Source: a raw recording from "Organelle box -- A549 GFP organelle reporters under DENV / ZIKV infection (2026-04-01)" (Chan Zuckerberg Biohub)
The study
Live A549 human lung adenocarcinoma cells, each well carrying one GFP-tagged organelle marker (SEC61B, TOMM20, EEA1 or CLTA), were imaged in 3D every 6 h on a spinning-disk confocal, uninfected or after adding Dengue or Zika virus. The collection lets organelle appearance be compared across these conditions over time.

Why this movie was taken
It is one of 17 Dengue fields with the EEA1 marker (wells C3, C4); this one is from well C3. Left: GFP-EEA1, marking early endosomes, as a maximum projection that may not span the full cell depth, shown with gamma 0.7; the brightest parts can saturate. Right: label-free phase of the same field, one plane, reconstructed from brightfield. Four frames, at 0, 6, 12 and 18 h after the first frame; filming began a few hours after virus was added, exact delay and dose not given. Scale 0.352 µm per pixel, each panel about 210 µm wide. No channel reports which cells are infected. Cells can move, divide or detach unseen between frames. Bleaching, drift and focus are uncorrected. The field was not chosen for what it shows and may be uneventful.

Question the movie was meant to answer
In a Dengue-exposed well, do the number, brightness or distribution of EEA1 spots, or the shape, number and arrangement of the cells, change over 18 h, or stay the same?

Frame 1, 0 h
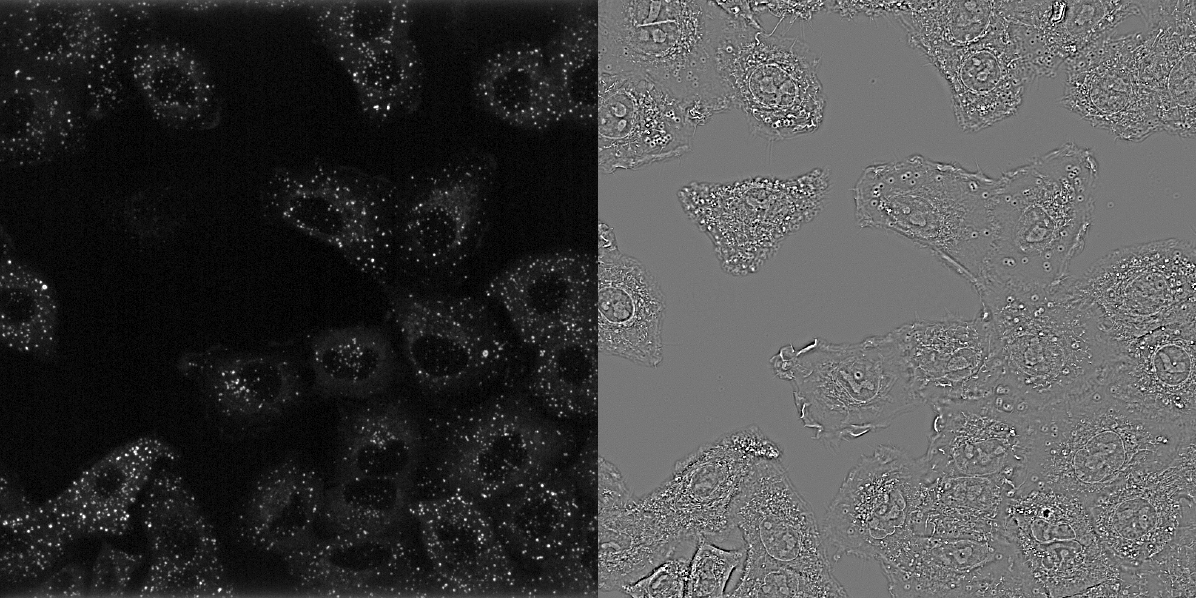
These A549 lung epithelial cells are sorting internalised cargo through early endosomes, the compartment marked by GFP-EEA1. EEA1 is a long tether recruited from the cytosol by Rab5-GTP and the lipid PI3P. It captures incoming vesicles for fusion, after which cargo is recycled or sent towards lysosomes. From other work, Dengue usually enters by clathrin-mediated endocytosis, passes through these endosomes, fuses from acidified endosomes (often late ones), then replicates on ER membranes. Since filming began hours after virus was added, much of the first entry wave has probably passed. The movie mainly tests whether later infection disturbs endosomes or cell health.

For now the endosomal system looks ordinary. Most cells hold many discrete puncta dispersed through the cytoplasm, some gathered beside the nucleus, over a faint haze that is probably unbound cytosolic EEA1. Puncta over the dark nuclei probably lie above or below them. One cell carries an enlarged, ring-like endosome, with EEA1 on its rim.

The cells are mostly flat and spread, joined in islands with open substrate between them. Marker level varies between neighbours. One isolated, angular cell packed with granules has almost no GFP; it may be a low expresser or stressed, and infection cannot be inferred.

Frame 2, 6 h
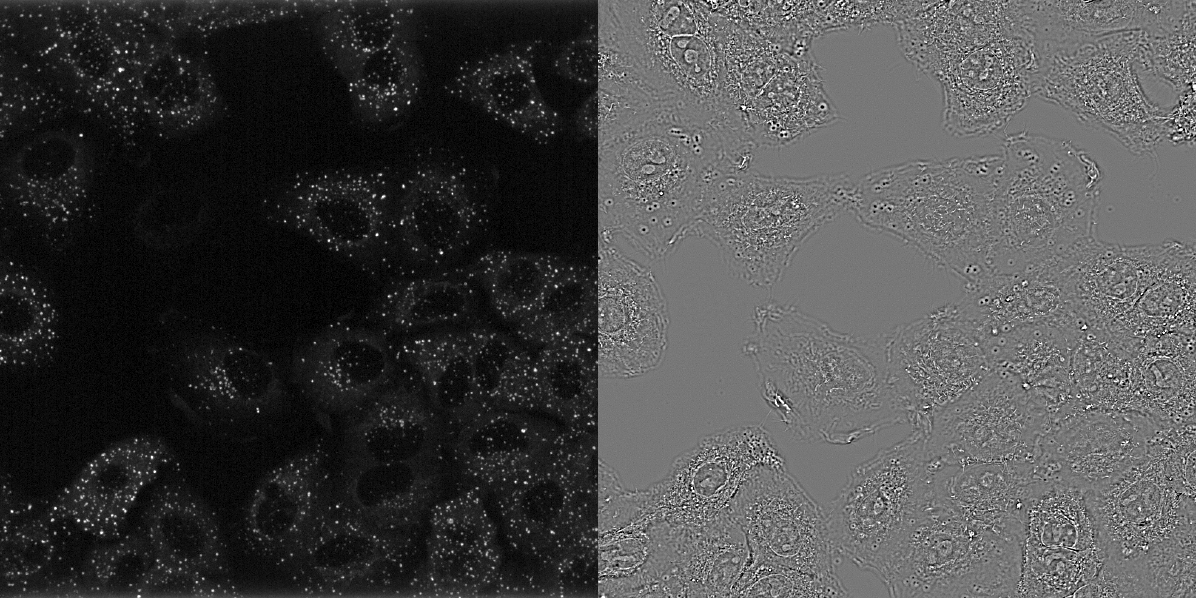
The cells are still spreading, moving and probably dividing, and their endosomes show no collapse or general loss. The granule-filled, nearly GFP-negative cell has flattened and now touches neighbours on both sides, joining formerly separate islands. Its faint GFP outlines a dark nucleus, so it looks like a viable low expresser, and my earlier suggestion of stress is less likely. Another cell has moved into or spread across the nearby gap.

The crowded island beside it now holds more nuclei, including close pairs of small ones where single larger nuclei lay before. Division is the likely reason, though no mitosis was caught and migration could contribute.

EEA1 still marks many separate puncta, so Rab5 and PI3P probably continue to recruit it. Some cells keep a cluster beside the nucleus, consistent with dynein-driven transport towards the centrosome. The ring-like endosome is no longer evident; it may have matured, split or moved. None of this indicates infection.

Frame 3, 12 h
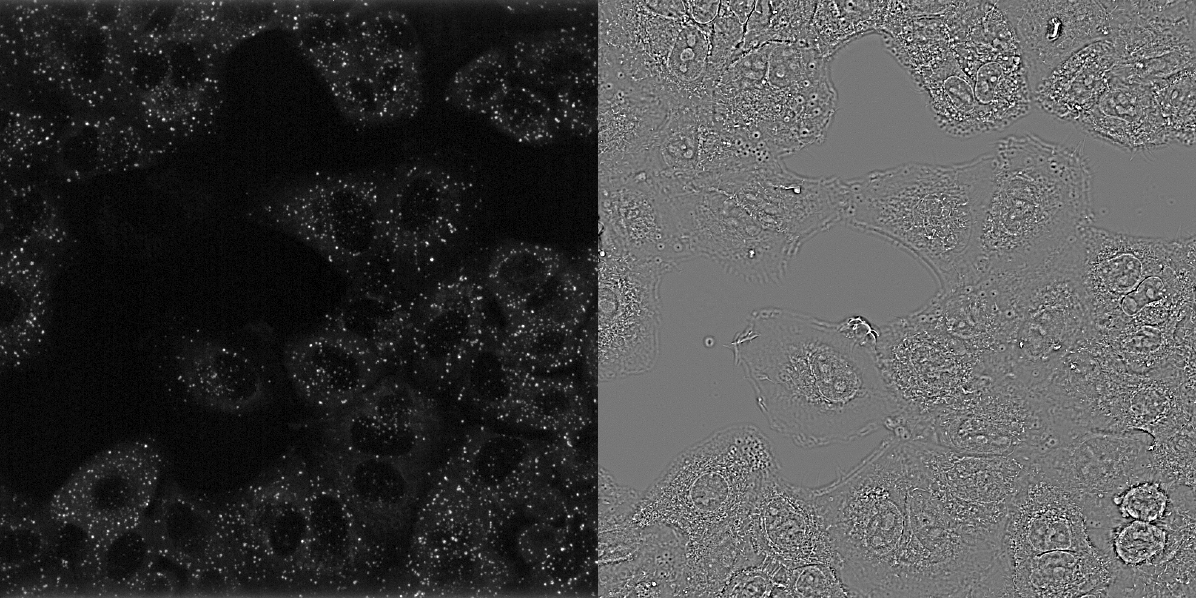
The cells are still dividing and filling in the sheet, with no clear sign of virus-induced damage. Two equal, rounded cells now sit pressed together in the crowded island, most likely daughters that have just separated and not yet respread. Elsewhere, nuclei lie in close pairs where single ones were before, which strengthens the case for division at 6 h. Paired rounding could also be early death, so the next frame should help.

The low expresser remains flat and attached, and may itself have divided: it now seems to hold two sets of nucleoli, with its faint GFP split into two patches on opposite sides. It trails thin fibres where its edge has probably retracted. Above the island, neighbouring cells have spread together around a smooth, inward-curving margin, probably under actomyosin tension.

EEA1 still marks many separate puncta, at about the same density per cell area as before, so recruitment is probably holding as the sheet grows. In the cell at the island's free edge, the brightest puncta beside the nucleus have dimmed, although the cluster has not clearly scattered. The bright cell at the lower left has also lost punctum brightness, while its cytoplasmic haze is steady. That argues against bleaching; less EEA1 per endosome or a focus change could explain it. The rounded pair shows few bright puncta, perhaps because it rises above the projected depth.

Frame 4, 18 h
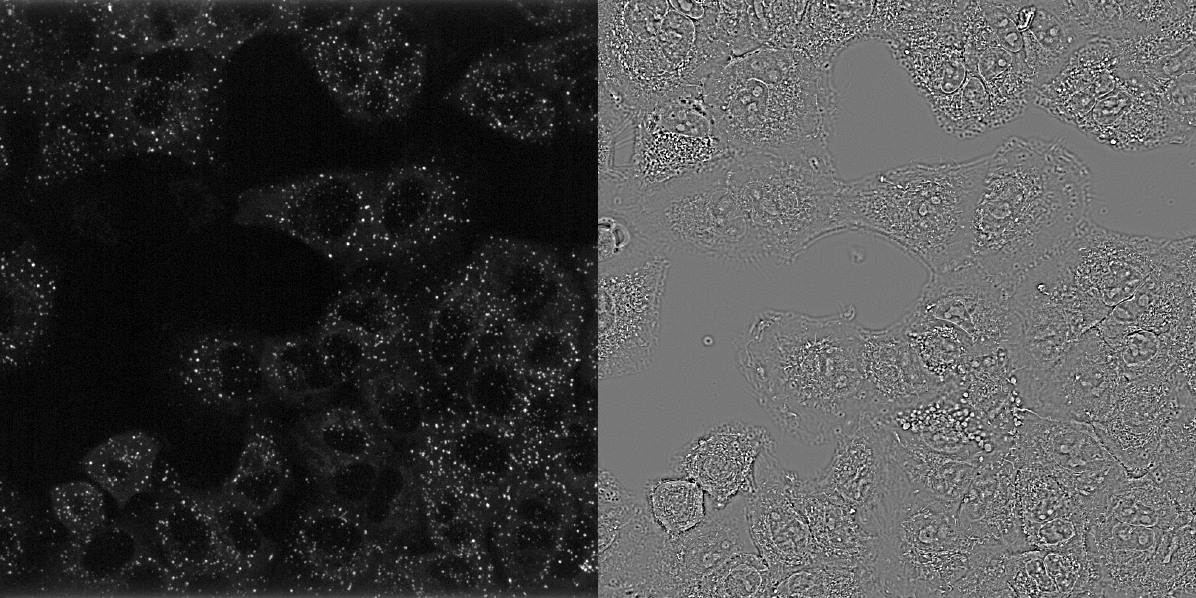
The cells have continued to divide, and EEA1 endosomes persist without general loss, clumping or swelling; one tight local cluster has appeared near the lower right edge. The rounded pair has been replaced by flat, attached cells, so they were probably daughters that respread, not dying cells. Near the lower left, two compact cells now occupy the place of one broad, GFP-bright cell. They are probably its daughters: the broad cell showed about 60 detectable puncta, and these hold about 30 each, as expected if endosomes are shared out at division. The low expresser's place now holds two clearly separate nuclei, each with its own faint GFP patch, so it has probably divided too. Fine fibres still fringe part of its lower edge.

Round, bright bodies about 2 to 3 µm wide have newly appeared on at least two cells in the crowded island, many of them strung along cell margins. EEA1 does not clearly rim them, so they are probably not swollen early endosomes. Several border small nuclei that lie where single larger ones were, so surface blebs on daughters still respreading are a good possibility; lipid droplets or vacuoles remain possible. Similar bodies also form in an uninfected well of this experiment, so they are no sign of Dengue by themselves. A granule-packed cell at the upper left still holds separate EEA1 puncta. Over 18 h, cell arrangement changed much more than the endosomes.

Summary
Rab5-GTP and PI3P recruit EEA1 from the cytosol to early endosomes, where it tethers incoming vesicles for fusion before cargo is recycled or sent on to lysosomes. From other work, Dengue passes through early endosomes and fuses mainly in late ones (PMC2592694), later replicating on ER membranes. At 0 h, A549 cells formed islands with open gaps, and most held dispersed EEA1 puncta, some clustered beside the nucleus. By 6 h the isolated low expresser had flattened and joined its neighbours, and the crowded island held more nuclei. At 12 h a rounded pair and newly paired nuclei pointed to ongoing division, and a smooth, inward-curving margin bounded one gap. By 18 h flat cells occupied the pair's place, the low expresser had probably divided, and two compact cells replaced one bright cell at the lower left, each with about half its puncta. Throughout, the cells kept many separate puncta at a steady density, so endosome identity was apparently maintained while the sheet grew. Round bodies appeared on several island cells and one cell became packed with granules late.

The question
The movie answers this partly. EEA1 puncta persist without general loss, clumping or swelling. Detectable spots rise from about 1540 to 1840, in step with cell cover (roughly 70% to 83% of the field), so density stays near five per 100 µm² of cell and typical spot brightness is level. Three uninfected fields from two wells span a similar range, about five to seven. Individual cells do differ in brightness and clustering. Cell number and arrangement change: nuclei become more crowded, division is probable at several sites, and cells fill gaps. Widespread rounding or loss of cells is not evident, and uninfected fields fill in likewise. Small changes within single cells cannot be judged, since bleaching, focus and projection depth are uncontrolled. Nor can the movie say whether Dengue caused or spared anything, because infected cells are unmarked and a few fields are too few to compare wells.

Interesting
1. At least two cells in the crowded island gained round, bright bodies between 12 and 18 h, without clear EEA1 rims. Several flank small nuclei where single larger ones lay, so they may be surface blebs on respreading daughters; lipid droplets or vacuoles are alternatives. The change is clear, its identity is not. Similar bodies arise in an uninfected field, so Dengue is not needed. A membrane dye with BODIPY and LAMP1, imaged every 10 minutes, would separate these.

2. The angular, granule-packed low expresser spread and joined its neighbours by 6 h, then probably divided, as two nuclei with separate faint GFP patches lie there by 18 h. Spreading is clear and argues against lasting damage; division is likely, but a mitosis was not caught. Faster imaging would test it, and antibody against endogenous EEA1 would show whether only the tagged protein is scarce.

3. Two cells' EEA1 puncta dimmed by 12 h while the cytoplasmic haze stayed nearly level. In the island's free-edge cell the brightest puncta lost about a third of their intensity from 0 to 12 h and largely recovered by 18 h, with no measurable scattering. In the bright lower-left cell they stayed dim in the probable daughters. EEA1 may have partly left endosomes, but a focus change is possible; I am unsure. Fast full-depth imaging with a PI3P probe would test this.

